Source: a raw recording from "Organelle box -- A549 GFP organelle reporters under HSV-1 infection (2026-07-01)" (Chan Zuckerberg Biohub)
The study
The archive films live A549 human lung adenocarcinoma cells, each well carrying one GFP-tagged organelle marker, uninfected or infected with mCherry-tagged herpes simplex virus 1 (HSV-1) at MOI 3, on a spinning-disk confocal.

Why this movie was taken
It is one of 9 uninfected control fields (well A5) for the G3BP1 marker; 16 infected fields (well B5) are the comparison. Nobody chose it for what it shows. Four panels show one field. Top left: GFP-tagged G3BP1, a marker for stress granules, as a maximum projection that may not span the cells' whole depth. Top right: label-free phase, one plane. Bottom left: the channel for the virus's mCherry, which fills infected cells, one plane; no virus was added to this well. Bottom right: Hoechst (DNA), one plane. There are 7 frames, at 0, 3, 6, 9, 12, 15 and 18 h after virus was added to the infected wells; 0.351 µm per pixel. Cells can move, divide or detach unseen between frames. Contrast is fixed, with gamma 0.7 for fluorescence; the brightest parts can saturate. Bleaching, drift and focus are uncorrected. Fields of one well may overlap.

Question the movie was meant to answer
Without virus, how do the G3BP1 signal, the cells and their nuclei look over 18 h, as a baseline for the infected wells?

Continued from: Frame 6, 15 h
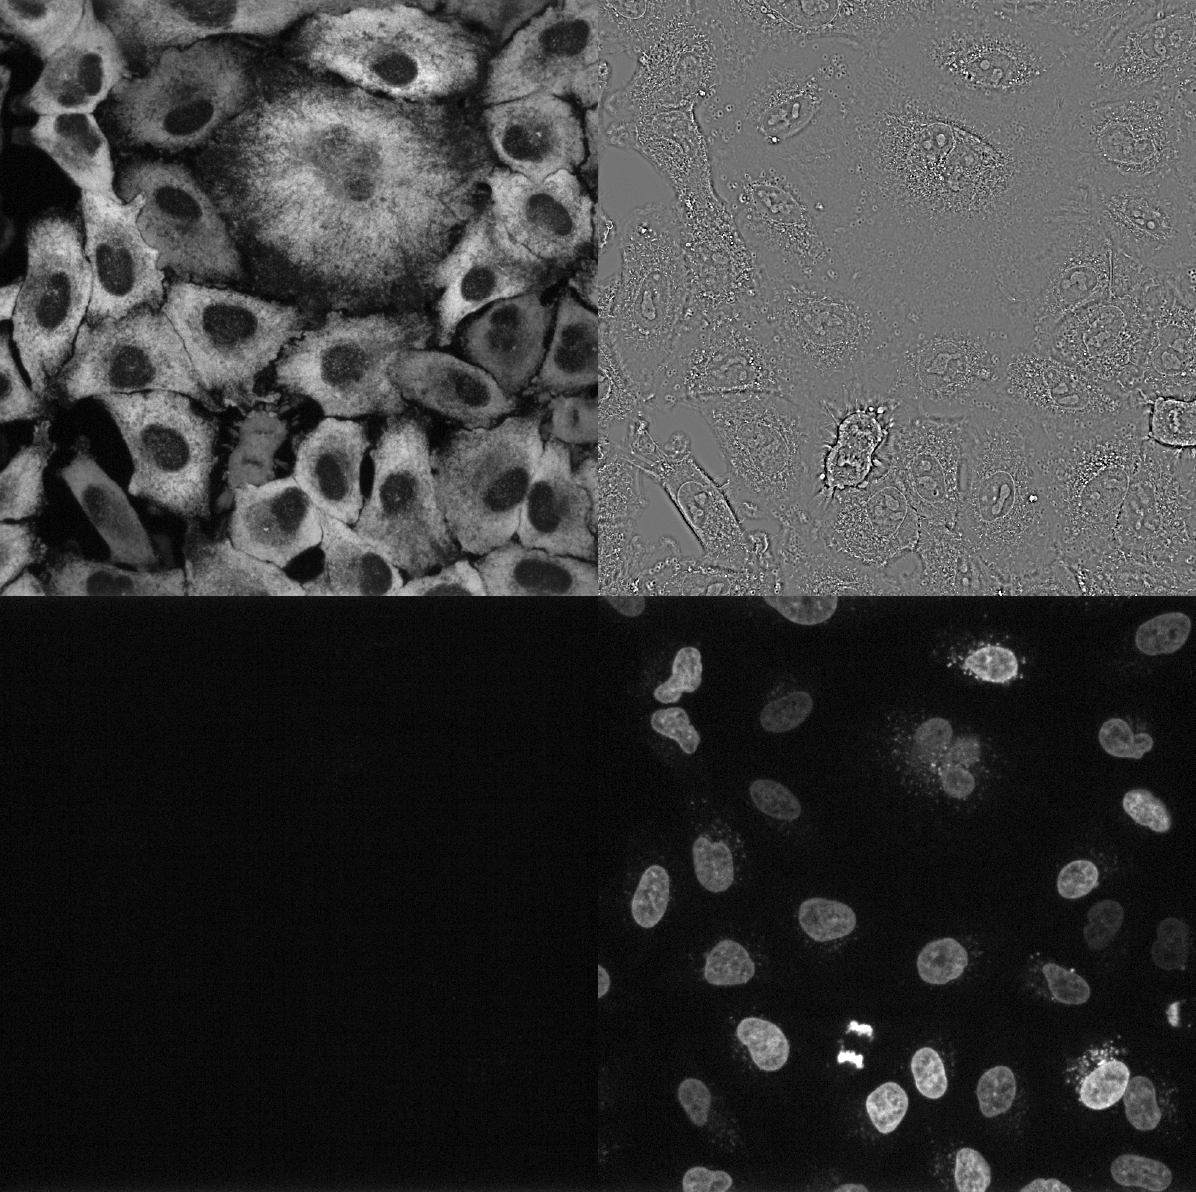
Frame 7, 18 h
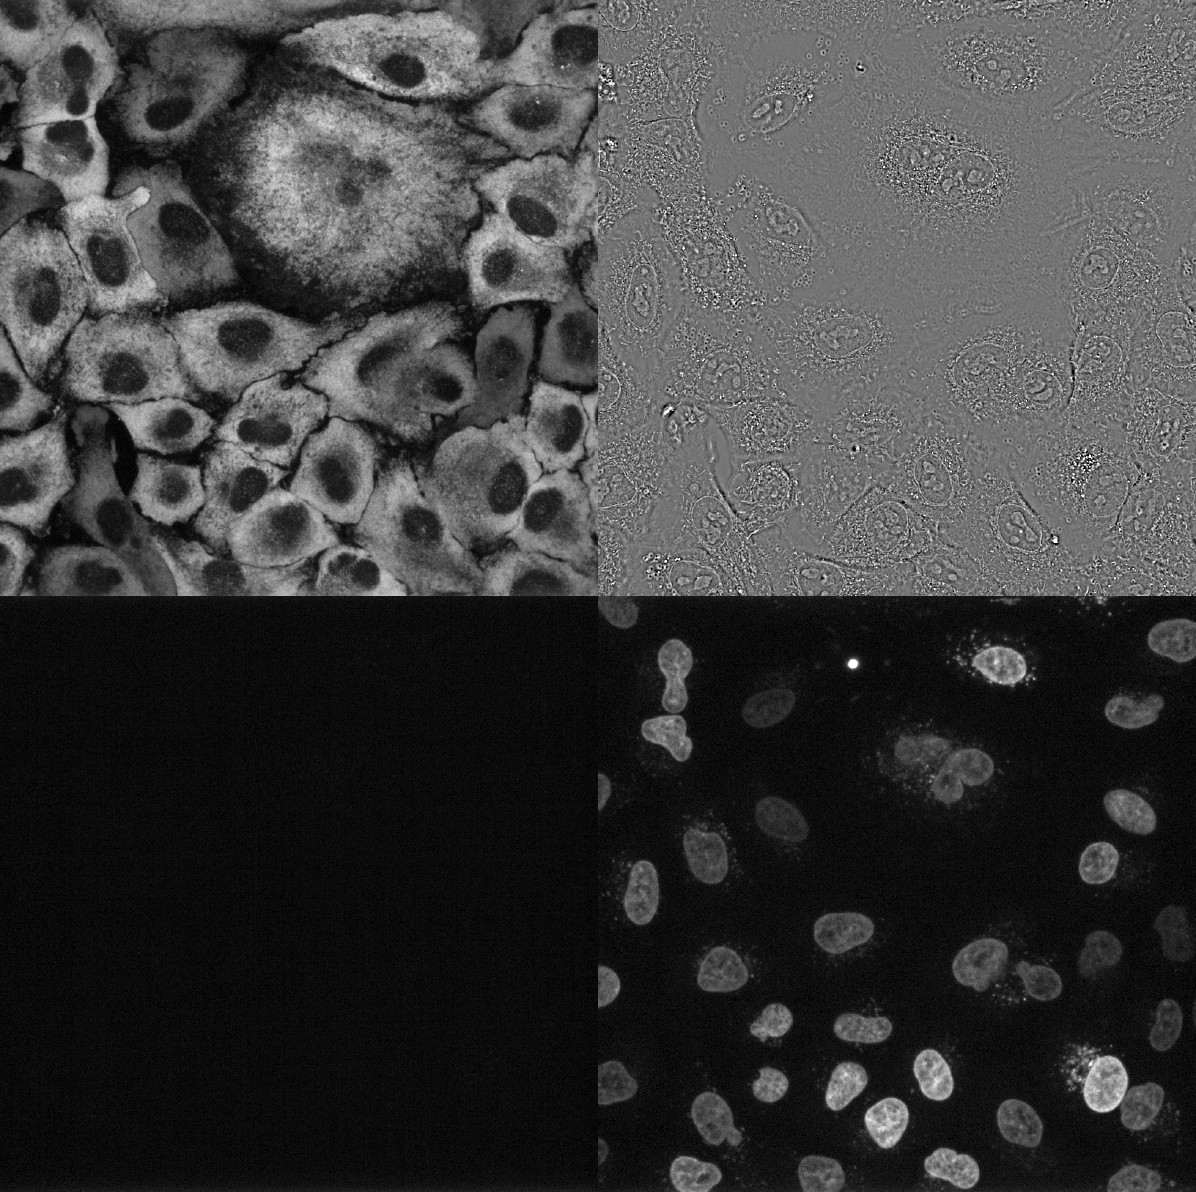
The uninfected cells have completed another round of division and are closing the monolayer. The late-anaphase cell has become two spread daughters with decondensed nuclei. Their cytoplasmic G3BP1 is bright again, so this lineage went bright, dim, bright within 6 h; redistribution and changed cell thickness explain that more easily than loss and resynthesis. The flat cell beside it has been replaced by two small cells with small nuclei, most likely daughters of a division that fell between frames. The rounded cell at the field's edge has also left mitosis, and no nucleus in view is now mitotic. The two daughters born between 12 and 15 h still have lobed nuclei, one now dumbbell-shaped, so this shape can last at least 3 h.

Around them the gaps have largely filled: G3BP1-bright cytoplasm now covers more than four-fifths of the field. The dim spindle-shaped cell has extended a broad-tipped process into the remaining space, and another cell has slid over or under its neighbour, whose nuclear shadow is partly veiled by G3BP1. That supports overlying cytoplasm as the reason the giant cell's nuclei look pale. The giant cell remains undivided, its G3BP1 now reaching further toward the neighbours on one side.

A compact Hoechst body without matching G3BP1 is probably debris. After 18 h there are still no widespread granules or mCherry-filled cells: crowding, migration and division alone produced no visible stress response at this sampling.

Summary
These uninfected A549 cells kept G3BP1 in its dispersed state for 18 h while they divided, migrated and filled open ground. In other work, stalled translation initiation releases mRNA that condenses G3BP1 into stress granules. Here it stayed diffuse in the cytoplasm and excluded from interphase nuclei, with only rare small spots. At 3 h, three cells were in mitosis, with G3BP1 throughout their rounded bodies. By 6 h, spread daughters occupied their places and excluded it again. Daughters separated and migrated at 9 h. Divisions were again visible at 12 h and 15 h, others fell between frames, and by 18 h the last late-anaphase cell had been replaced by two bright, spread daughters. Envelope breakdown and re-formation probably explain this cycle of mixing and exclusion, while rounding and limited optical depth may add to the dimming. The giant multinucleate cell never divided. Nuclei in view rose from just over 20 to nearly 40, through division and entry from the edges, and G3BP1-bright cytoplasm grew from about half to more than four-fifths of the field.

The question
For this field, the movie answers clearly at the sampled times. At 0, 6, 9 and 18 h, G3BP1 is diffuse and cytoplasmic, and no cell forms widespread granules. Cells spread and pack together, and nuclei are mostly smooth but sometimes lobed or budded. The 3, 12 and 15 h frames show that rounding, condensed DNA and evenly spread or dimmer G3BP1 also arise from normal mitosis, so none alone indicates HSV-1. No cell fills with mCherry. Two other control fields, sampled every 6 h, look alike. In two infected fields, by contrast, many cells retract and stay rounded, mCherry fills them from about 6 h onward, and Hoechst later outlines many nuclear rims, while G3BP1 stays mostly diffuse, with scattered spots in only a few cells. As a baseline it is still partial: fields of one well are not independent replicates, short-lived granules could fall between frames, bleaching and focus are uncorrected, and no stressed positive control shows how fully this reporter can condense.

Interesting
1. The giant cell holds several nuclear bodies that rearrange, while its G3BP1 stays in a radiating pattern. It may be a polyploid or senescent cell with RNA-protein complexes arranged along microtubules or ER. Its large size and lack of division are clear; the cause is a guess. Senescence staining, DNA content, and tubulin or ER labelling with nocodazole would test this.

2. Nuclear lobing comes and goes without virus. Two strongly lobed nuclei in the lower cluster at 0 h are broader and smoother by 9 h, while two daughters of a smooth-nucleus cell have lobed nuclei at 15 h and still at 18 h. Lobing may follow mitosis and fade as the nucleus flattens during spreading, as folded envelopes do in other cells [PMC10308086], although rotation or a change of focal plane could contribute. I am moderately sure. Frequent z-stacks with a lamin marker from mitosis onward, on narrow and wide adhesive patterns, would test this.

3. The dim cell beside the giant cell produced two dim daughters, seen at 15 and 18 h. Low reporter expression may be inherited, but all are flat, so thinness could explain it. I am moderately sure of the lineage and unsure of the cause. Full-depth imaging with a volume dye, or sorting and regrowing dim cells, would test it; an arsenite dose series would show whether G3BP1 level shifts granule formation.

